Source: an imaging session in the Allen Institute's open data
# Fast motion quiets a column of visual cortex, while the cells that prefer it gather in one thin sheet

A bold pattern racing across the visual field might be expected to excite the visual cortex. In this mouse it did the reverse. When stripes swept past at 200 degrees per second or more, a column of nearly 2,900 neurons became 40% less active than it was in front of an empty grey screen.

One small group preferred the fast stripes and was vigorously excited. These cells lay mostly in a sheet 205 to 243 µm below the surface, mingled with suppressed neighbours, and they were sharply tuned to the stripes' orientation. Only 38 µm below that sheet lay the most strongly silenced plane in the column.

## The circuit and the experiment

The primary visual cortex receives the eye's signals through the thalamus. Thalamic axons end most densely in layer 4, which drives layers 2 and 3 above it, while layer 5 below sends much of the output. Local inhibitory cells restrain each stage. The cortex is known to favour slower changes than the thalamus does: in anaesthetised mice its neurons respond best near 3 cycles per second (Hz), and responses halve by about 8 Hz (Camillo and colleagues, 2020).

This male mouse, nearly four months old, carried the calcium indicator jGCaMP8s in neurons generally, excitatory and inhibitory alike. The indicator was tethered to ribosomes, which concentrates it in cell bodies. A two-photon microscope followed 2,862 cells for about an hour, in eight stacked planes 400 µm wide and 47 to 320 µm deep, each sampled 9.5 times a second. Below, "activity" means firing inferred from the calcium signal, and ΔF/F is the fractional rise in a cell's brightness.

The mouse had no task and was free to run on a disc, which it did for 11% of the time. It saw 1,090 drifting gratings in eight directions, each lasting two seconds and followed by one second of grey. Thirty blank trials were mixed in. One block varied contrast from 5% to 80% at a drift rate of 1 Hz. The next varied drift rate from 1 to 15 Hz at 80% contrast. After six minutes of grey, both blocks were run again. "Slow" here means 1 and 2 Hz, or 25 and 50 degrees per second. "Fast" means 8 and 15 Hz, or 200 and 375 degrees per second.

Layers were not marked. Cell bodies were smallest and most crowded at 243 and 281 µm, just under 13 µm across, and larger at 320 µm, about 15 µm. That looks like layer 4 lying on the top of layer 5. Other imaging work puts layer 4 nearer 350 µm, however (O'Herron and colleagues, 2020), so layer names in this account are guesses.

## Fast gratings push the column below its resting level

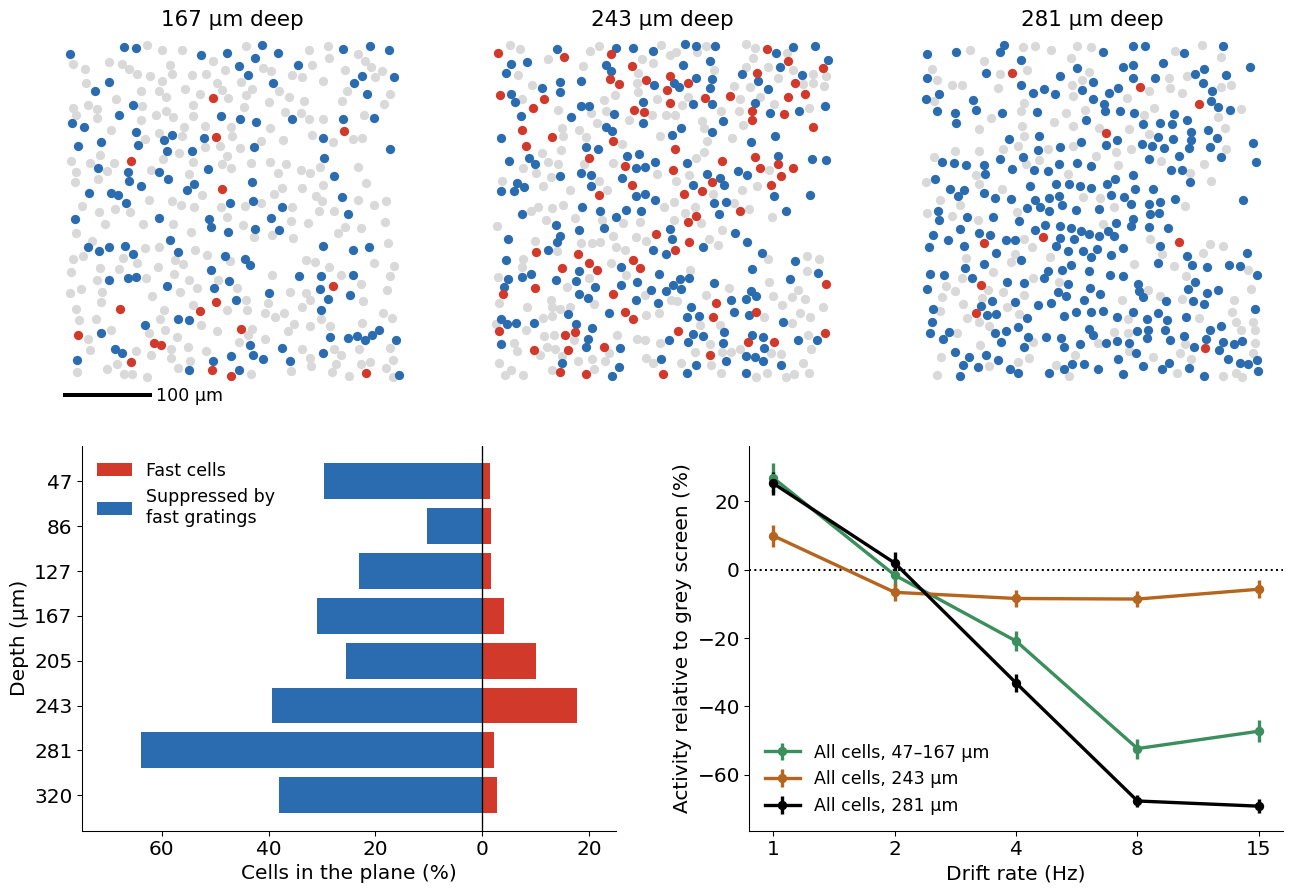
The maps show three planes from above, with suppressed cells in blue and cells that prefer fast gratings in red. The lower panels show how both effects depend on depth.

Across the whole column, a 1 Hz grating raised activity 22% above that on blank trials. A 2 Hz grating left the total unchanged, and 4 Hz lowered it by 19%. Fast gratings lowered it by 40%, with a 95% interval of 32 to 47%. They significantly suppressed 34% of cells and excited 14%, taking all directions together, where chance would give 0.1% and 2%.

The resting level itself shifted, being nearly 40% higher in the drift-rate blocks than in the contrast blocks. Against blanks from their own blocks, 1 Hz gratings added only 5%, within the noise, while fast gratings removed half the activity. The loss was 31% against the long grey interval and 46% when the mouse was still. It was also present in uncorrected fluorescence, where cell bodies at 281 µm dimmed twice as much as the tissue around them.

The upper four planes lost half their activity. The plane at 281 µm lost 68%, and 64% of its cells were suppressed. Its signal fell below the grey-screen average on every one of 219 fast trials. This plane was also the busiest at rest, so it had the most to lose. Of the column's most active tenth of cells on grey, about three-quarters were suppressed, above 281 µm as well as at that depth. Suppression therefore seems to be widespread, seen best wherever there is ongoing firing to remove.

Cells that merely failed to follow a fast stimulus would stay at rest. These cells fell below rest, so something must either inhibit them or withdraw their background drive. A likely explanation is that fast input continues to recruit inhibition after it has stopped exciting most cells effectively. The session did not measure inhibition directly.

## A sheet of cells prefers speed

A minority of 176 cells, 6% of the total, responded more to fast gratings than to either slow gratings or grey. These "fast cells" supplied 3% of the column's activity on blank trials and 26% during fast motion.

Of these, 127 lay in two adjacent planes. Fast cells made up 10% of the cells at 205 µm and 18% at 243 µm, then just 2% at 281 µm. In all other planes they made up 1 to 4%. Within the 243 µm plane they were scattered at random. Their firing nearly cancelled a 54% fall among their neighbours, so that the plane's average looked almost indifferent to fast motion.

The sheet had no monopoly on responding to fast gratings. At least one fast direction excited 23% of the column's cells, half of them outside the sheet. At 320 µm the share was 28%, and that plane lost only a quarter of its activity.

The fast cells' preference lasted. Of 151 identified from the first drift-rate block alone, 99% still favoured fast over slow gratings in the second, 34 minutes later. The sheet was equally clear in uncorrected fluorescence and in the still mouse.

All but two of the sheet's 127 fast cells were tuned. A grating at right angles to the preferred one typically drew only 7% of the best response, although the opposite direction drew over half. Such sharp orientation tuning is more typical of excitatory cells than of fast-spiking inhibitory cells. In speed preference they formed the long tail of a continuous distribution, so they need not be a separate cell type. One guess is that a fast class of thalamic axon ends at this depth, near the border of layers 3 and 4.

## Fast cells respond early, and the column rebounds later

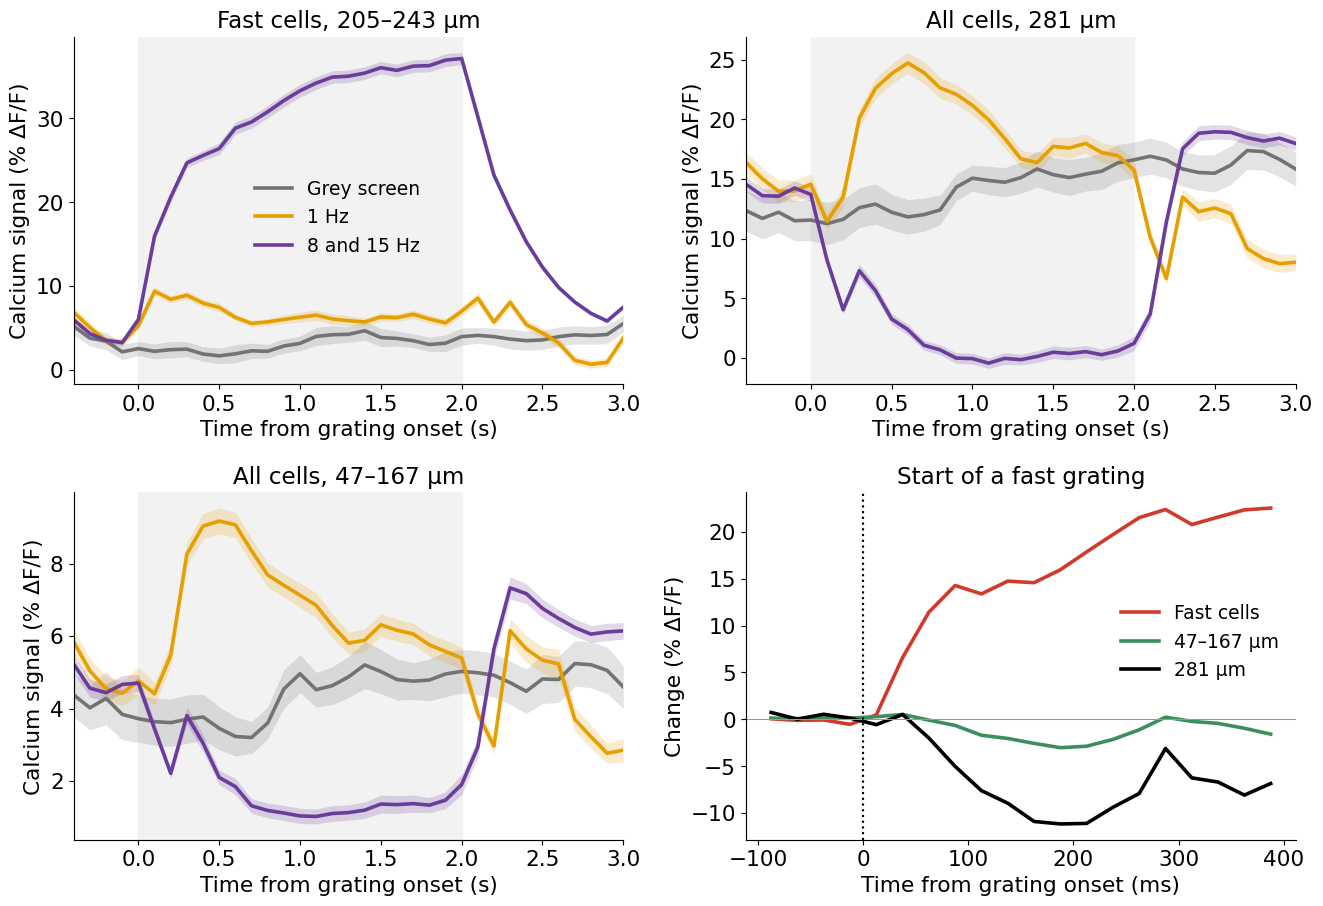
The shaded period marks the grating, and the last panel enlarges its beginning. Fast cells began to brighten about 50 ms after onset and stayed bright for the full two seconds. Cells at 281 µm were dimming by 100 ms. They reached a first trough near 200 ms, recovered briefly near 300 ms, and then sank to a floor until the grating ended. The upper planes followed the same sequence. Even a 1 Hz grating did not lift the 281 µm plane above its starting level until about 200 ms had passed.

So early a response would fit direct thalamic input to the fast cells, although their apparent lead may partly reflect calcium falling more slowly than it rises. They might silence the others through local inhibitory cells, or a shared input could produce both effects in parallel. On trials when fast cells responded more than usual, suppression at 281 µm was no deeper (correlation −0.06), but that plane had little room left to fall.

When a 15 Hz grating vanished, the column rebounded. Between 0.2 and 0.7 seconds later, its activity was 1.4 to 1.7 times the grey level, depending on which blank trials served as the reference. After a 1 Hz grating it was only 0.8 times that level. The calcium signal itself reached just 1.1 to 1.4 times the grey level after 15 Hz, so the size of the overshoot is uncertain.

The effect carried into the next trial. A slow grating drew 12% more activity when it followed a fast grating than when it followed another slow one, although the difference was marginal in still trials alone. Silenced cells probably recover from adaptation, while cells driven by slow gratings accumulate it.

## Direction selectivity peaks at the same depth

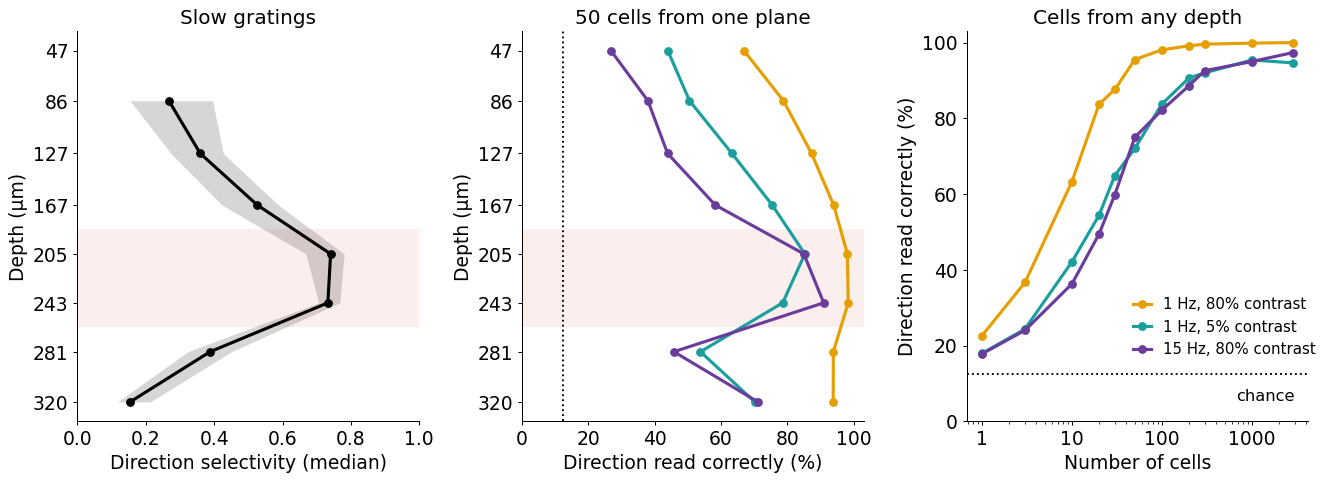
The pink band marks the sheet. The left panel shows how strongly tuned cells favoured one direction of slow motion over its opposite, on a scale where 0 means no preference and 1 means a response to one direction only. Each cell's favourite was taken from the first half of the session and its selectivity from the second.

Median selectivity climbed from 0.27 at 86 µm to 0.53 at 167 µm, and reached 0.74 and 0.73 in the two planes of the sheet. That is roughly a sixfold preference. It then fell to 0.39 at 281 µm and 0.15 at 320 µm. The sheet's ordinary cells were just as selective when the fast cells were left out, and the peak remained among cells with responses of similar size. Untuned background firing explains part of the drop at 281 µm, but little of the drop at 320 µm.

A rise in direction selectivity with depth has been reported before (O'Herron and colleagues, 2020). This column shows the far side of the peak as well. Layer 4 cells are known to build direction selectivity by combining brief and sustained thalamic inputs from neighbouring points in space (Lien and Scanziani, 2018). Cells above and below the sheet may dilute it by pooling inputs that share an orientation but prefer opposite directions.

## A few dozen cells carry the direction, and they keep their preferences

The middle and right panels show how often a simple linear readout identified the direction on trials it had not seen, where chance is 12.5%. For a strong 1 Hz grating, 10 randomly chosen cells gave 63% correct, 20 gave 84% and 50 gave 96%. Reaching about 90% took 200 cells at 5% contrast, and a similar number at 15 Hz.

For fast motion, it mattered greatly which cells were consulted. At 15 Hz, 50 cells from 243 µm gave 91% correct, against 71% from 320 µm, 46% from 281 µm and 44% from 127 µm. Twenty fast cells gave 90%, but 200 cells drawn from all the others still gave 88%. The quieted column thus held an accurate account of the stimulus, richest in the fast cells but not confined to them.

Preferences changed little over half an hour. Of 1,463 cells clearly tuned to strong gratings in the first half, 73% had exactly the same best direction in the second. Dividing the trials at random, regardless of time, gave only a few points more, so most of the apparent change was trial-to-trial variability. The cells' preferences for fast versus slow motion correlated at 0.92 between halves. Such stability would be expected if wiring sets the tuning.

## Contrast changes which cells fire

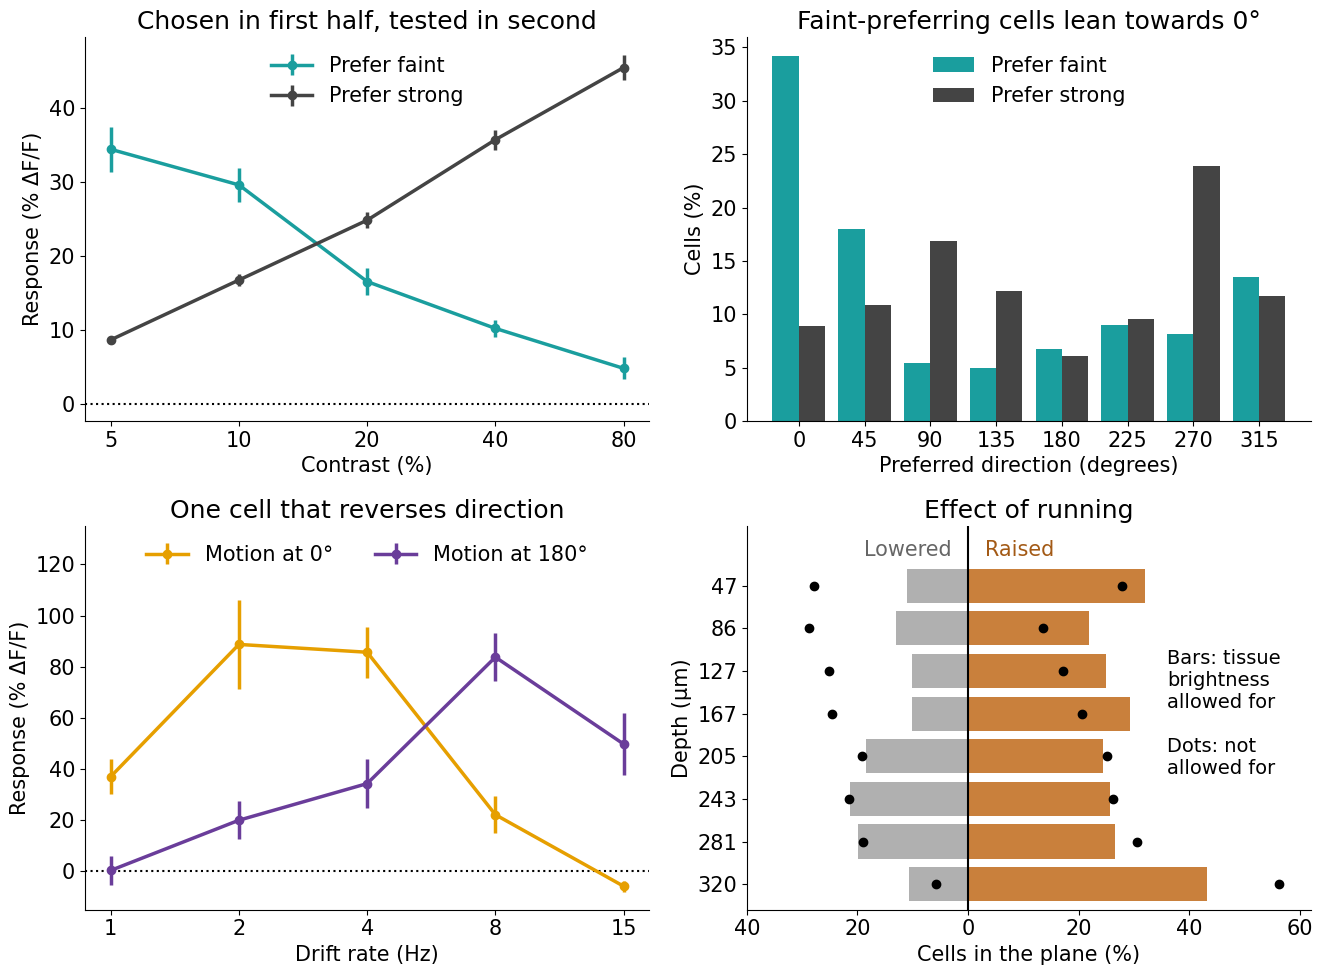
The upper panels compare two groups of cells with opposite tastes in contrast. Even at 5% contrast, 55% of all cells distinguished among directions, compared with 79% at the highest contrast. Raising contrast sixteenfold enlarged the column's initial burst by about two-thirds, yet changed its sustained activity by less than 10%.

The total stayed level partly because some cells withdrew as others joined. Among 2,080 responsive cells, 39% significantly preferred contrasts of 40 to 80%, and 10% preferred 5 to 10%. Of the faint-preferring cells identified in the first half alone, 94% kept that preference in the second. Their average response fell from 34% ΔF/F at the faintest contrast to 5% at the strongest.

These cells also leaned towards one direction. About 35% preferred motion at 0°, which is front-to-back in the Allen Institute's convention, against 9% of the cells that preferred strong gratings.

Millman and colleagues (2020) found such a bias strongly in VIP interneurons, which inhibit other inhibitory cells, slightly in layer 2/3 pyramidal cells, and not in deeper ones. They proposed that VIP cells amplify weak input until stronger contrast recruits inhibition from somatostatin cells. That mechanism could apply here. Faint-preferring cells made up 8 to 14% of responsive cells at every depth, and 23 of the 48 in the two deepest planes favoured 0°. With layers and cell types unmarked, this need not contradict their result.

## A few cells reverse direction, and others prefer an empty screen

Eleven cells preferred one direction when gratings were slow and the opposite direction when they were fast, against about 290 that clearly kept the same one. Eight of the eleven lay in the sheet. The example at lower left, from 281 µm, favoured 0° up to 4 Hz and 180° at 8 and 15 Hz. Five reversals were detectable from the first half alone, and all five recurred in the second.

A motion detector built on a fixed delay can behave this way. Once the delay exceeds half a cycle of the grating, its inputs line up better for the wrong direction, much as a filmed wheel seems to turn backwards. A switch between 4 and 8 Hz would imply a delay of roughly 60 to 125 ms. In keeping with this idea, the sheet's fast cells lost direction selectivity as speed rose, from 0.73 at 1 Hz to 0.31 at 15 Hz. The delay is a guess, and two overlapping cells with opposite preferences could mimic any single reversal.

About 110 cells, 4% of the column and spread over every depth, responded best when an expected grating was replaced by grey. They averaged 30% ΔF/F on blank trials, 13% at the faintest contrast and 2% at the strongest. During the long grey interval they kept about half their blank-trial signal, so surprise alone cannot explain them. Even a faint pattern may recruit enough inhibition to hold them down.

## Running mainly recruits the deepest plane

The lower right panel shows a different boundary. With the stimulus taken into account, running raised the signal of 56% of cells at 320 µm and lowered that of 7%. In the upper four planes it raised 18% and lowered 28%. The upper tissue itself dimmed during running, however, as blood flow or brain movement could cause. Allowing for tissue brightness reversed the balance there, to 26% raised and 11% lowered, while 43% of the deepest cells remained excited. Without that allowance, 30 random cells ranked a running trial above a still one 89% of the time, and 100 cells did so 96% of the time.

Running did not rescue the upper column from fast motion. During fast gratings it raised activity at 320 µm by 67%, while the upper planes showed a further fall that the dimming could account for. The familiar boost from running was inconsistent in the upper planes: 43% for strong gratings in the contrast block, but absent for slow gratings in the drift-rate block.

The large cells at 320 µm may receive more of the motor and arousal signals that reach visual cortex. This is the least secure finding, because nearly all the running came in the second half and no record of the pupil or eye movements was available.

## What this column suggests

In this one column, cells 205 to 243 µm deep were the most selective for direction and included most of those that preferred fast motion. The cells just beneath were busy at rest and strongly silenced by speed, and those deeper still were the most engaged by running. An average over depth would have blurred these distinctions.

Whether other mice share this sheet is unknown. Only one stripe width was used, so the cells could be tuned either to speed or to flicker rate. If the sheet does reflect a distinct thalamic input, fast-preferring axons should end at that depth. If inhibition causes the silence, the cells beneath should receive growing inhibitory current, relative to excitation, as gratings speed up.

